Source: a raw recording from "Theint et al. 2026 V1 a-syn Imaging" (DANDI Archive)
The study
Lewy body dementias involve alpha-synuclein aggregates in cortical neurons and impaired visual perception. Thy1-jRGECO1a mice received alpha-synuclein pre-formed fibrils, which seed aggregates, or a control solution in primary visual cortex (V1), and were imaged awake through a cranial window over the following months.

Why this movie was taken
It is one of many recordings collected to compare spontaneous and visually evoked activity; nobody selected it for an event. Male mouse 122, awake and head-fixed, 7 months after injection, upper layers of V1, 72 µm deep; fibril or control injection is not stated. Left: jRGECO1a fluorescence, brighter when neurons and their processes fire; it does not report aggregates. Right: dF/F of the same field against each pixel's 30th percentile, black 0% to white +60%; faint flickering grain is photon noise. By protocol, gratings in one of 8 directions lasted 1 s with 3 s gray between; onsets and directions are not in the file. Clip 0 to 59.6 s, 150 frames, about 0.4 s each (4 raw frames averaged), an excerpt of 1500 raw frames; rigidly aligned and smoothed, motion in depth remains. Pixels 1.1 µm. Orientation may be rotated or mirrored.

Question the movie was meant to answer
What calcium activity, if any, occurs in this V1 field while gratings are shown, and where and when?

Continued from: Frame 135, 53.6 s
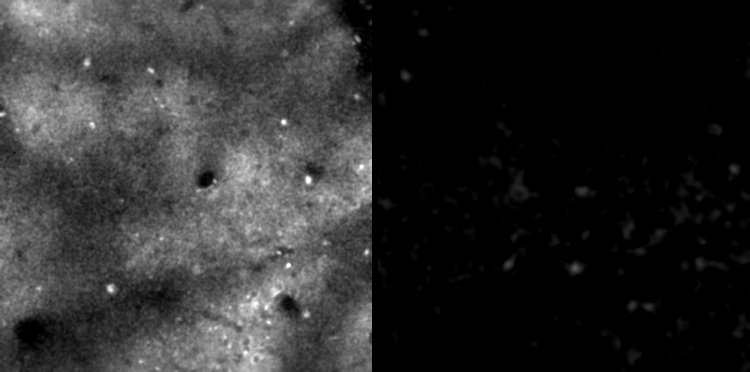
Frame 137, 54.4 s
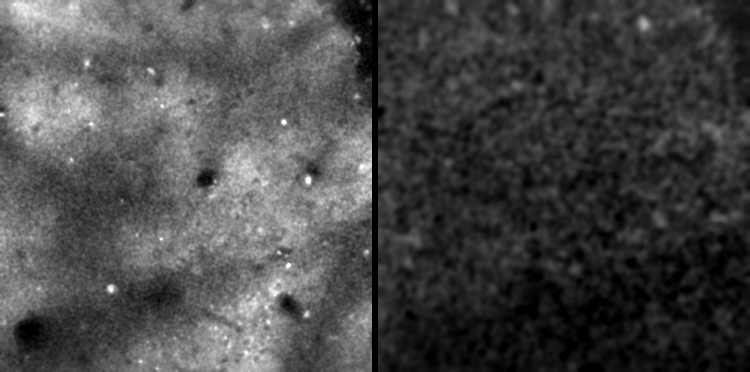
The neuropil regains signal away from the bright puncta, while the tissue around them lags. Most of the field is back near baseline by 54.0 s, fairly evenly. By 54.4 s the far side is modestly raised, but the puncta region stays near baseline. Shared calcium entry into far-side dendrites and axons could contribute. However, several small bright structures and rings among the puncta are lost from the raw signal at the same step, so tissue tilting in depth probably explains much of this contrast. The thin capillary stays visible, which argues against a large shift.

Locally, the element that led at 52.8 s is gone by 54.0 s. What remains beside the round vessel is its adjoining partner, which stands out most at 54.0 s and is fading by 54.4 s, so the two probably have separate time courses. A small element near the far field edge, faint at 54.0 s, strengthens by 54.4 s and appears in the raw signal too. It may be a starting transient or a structure refocusing; no decay is yet seen. No grating response can be assigned.

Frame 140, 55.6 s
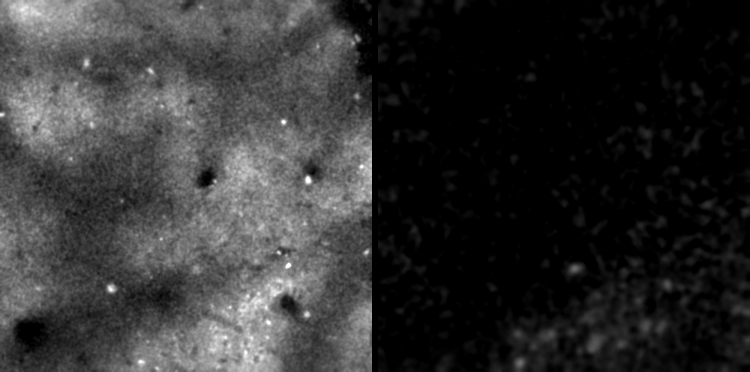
A small cell beside the dark band gives a brief, transient-like signal while the neuropil contrast reverses across the field. Weak at 54.4 s, the cell is by far the strongest element at 54.8 s, is still bright at 55.2 s and is weak by 55.6 s, with the raw signal following. This fast rise and slower fall suits calcium entry during spiking. Its earlier peaks at 47.2 and about 51 s place this one about 4 s later again, in step with the grating cycle. A second element nearer the bright puncta peaks with it and has mostly faded by 55.2 s; it is the one that has recurred about every 4 s, so a shared stimulus response or a shared shift in depth could link them. The far-edge candidate from 54.4 s fades without a clear transient.

By 55.6 s neuropil around the puncta is modestly raised, with many small elements, while nearly all the rest falls slightly below baseline. Shared local input could contribute, but this reversal of the 54.4 s contrast suits tissue tilting back, weakening the 17.6 s case for coordinated neuropil activity. No response to a particular grating direction can be assigned.

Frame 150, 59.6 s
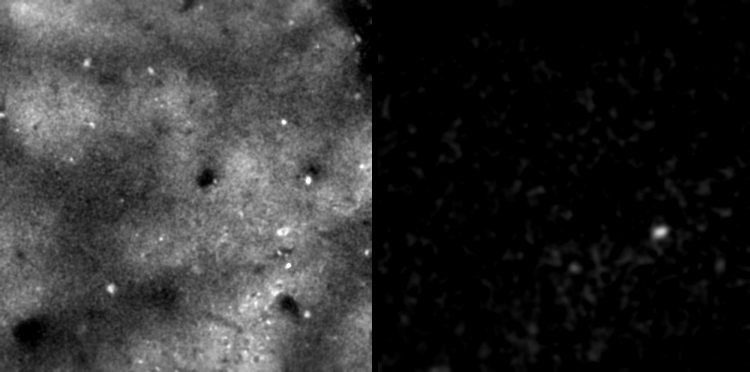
The small cell beside the dark band gives its most sustained signal yet, probably from repeated spiking. Near its surroundings at 56.8 s, it is over 60% above them at 57.2 and 57.6 s, eases at 58.0 to 58.4 s, peaks again at 58.8 s at nearly 80%, is still strong at 59.2 s and weak by 59.6 s. The later peak again falls about 4 s after the last. It stays bright while the neuropil pattern changes and through a field-wide loss at 59.2 s, so changing calcium explains this better than refocusing.

A ring-shaped element among the puncta rises at 57.2 s, peaks at 57.6 s and fades through 58.0 and 58.4 s, a transient-like course for a small soma. Another, toward the central round vessel, is faint from 58.4 s and strong by 59.6 s as a ring in the raw signal, probably the small soma active at 24.0 to 24.8 s; its decay is not seen. The element that recurred about every 4 s is missing this time.

Neuropil, modestly raised at 57.6 s, again falls first around the puncta, then everywhere by 59.2 s, suggesting tilt, and has mostly recovered by 59.6 s. The clip ends with plausible local activity, some of it in step with the grating period, but no onset to tie it to a grating.

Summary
Spiking or strong dendritic depolarisation admits calcium, which brightens jRGECO1a. At this depth the diffuse signal probably comes mainly from apical dendrites and axons, and the compact, sometimes ring-shaped elements from small somata or dendrites in cross-section. The indicator fades fast in Thy1-jRGECO1a mice (half-decay 0.11 to 0.18 s [PMC6181368]), so losing an element within one 0.4 s frame does not argue against calcium. The clearest transients were in a cell beside the dark band (peaks near 15.2, 47.2, 51, 52.4, 54.8, 57.6 and 58.8 s) and a ring-shaped cell among the bright puncta (17.6 and 32.0 s).

The neuropil repeatedly rose and fell, with field-wide losses at 3.2, 8.0, 11.2, 21.2, 28.0, 47.6, 51.6, 53.6 and 59.2 s. Its strongest periodicity is 4.0 s, the protocol's grating cycle; on average the field swings by about 12% per cycle, and the region around the puncta peaks some 0.8 s before the far side. Vessel outlines and a steady punctum change with the same period, so the tissue moves or tilts in depth within each cycle.

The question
The movie answers partly. Plausible calcium activity occurs as sparse, local signals in small cells, mainly around the bright puncta and beside the dark band. There is also a real 4 s rhythm. One element between the central round vessel and the puncta brightens at the same phase in 14 of 15 cycles, with a 4 s spacing from 2.8 s on, and neuropil follows the cycle less regularly. Stimulus-locked signal is therefore likely.

Whether it is a visual response is unresolved. Gratings do drive V1 neuropil in other work [PMC5519560], but axial shifts of several micrometres in awake mice can mimic activity, above all in structures smaller than somata [PMC7318612]. Onsets and directions are unavailable, so tuning cannot be judged, and nothing here bears on fibril effects.

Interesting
1. The recurring element brightens as a steady punctum nearby dims in the same cycle. Opposite phases at neighbouring sites suit refocusing by stimulus-locked movement; an untuned visual response is the rival. I am confident of the rhythm, less so of its cause. Fast volumetric imaging with stimulus times and a calcium-independent structural label would decide.

2. The cell beside the dark band peaks about 4 s apart late in the clip (47.2, 51, 54.8, 58.8 s), with extra peaks between, and decays smoothly after 47.2 s. It may be a superficial neuron bursting to successive gratings; confidence in real activity is moderate to high, in visual drive low. Stimulus times, treadmill and pupil recordings would separate vision from arousal.

3. Several bright puncta persist from 0.0 to 59.6 s with little lasting dF/F change. They could be indicator-filled lysosomes, which occur in these mice [PMC6181368], swollen neurites or autofluorescent deposits; confidence in their identity is low, and they cannot be called aggregates. Spectral imaging, LAMP1 and phospho-synuclein staining of the same field, and comparison with control mice would distinguish these.

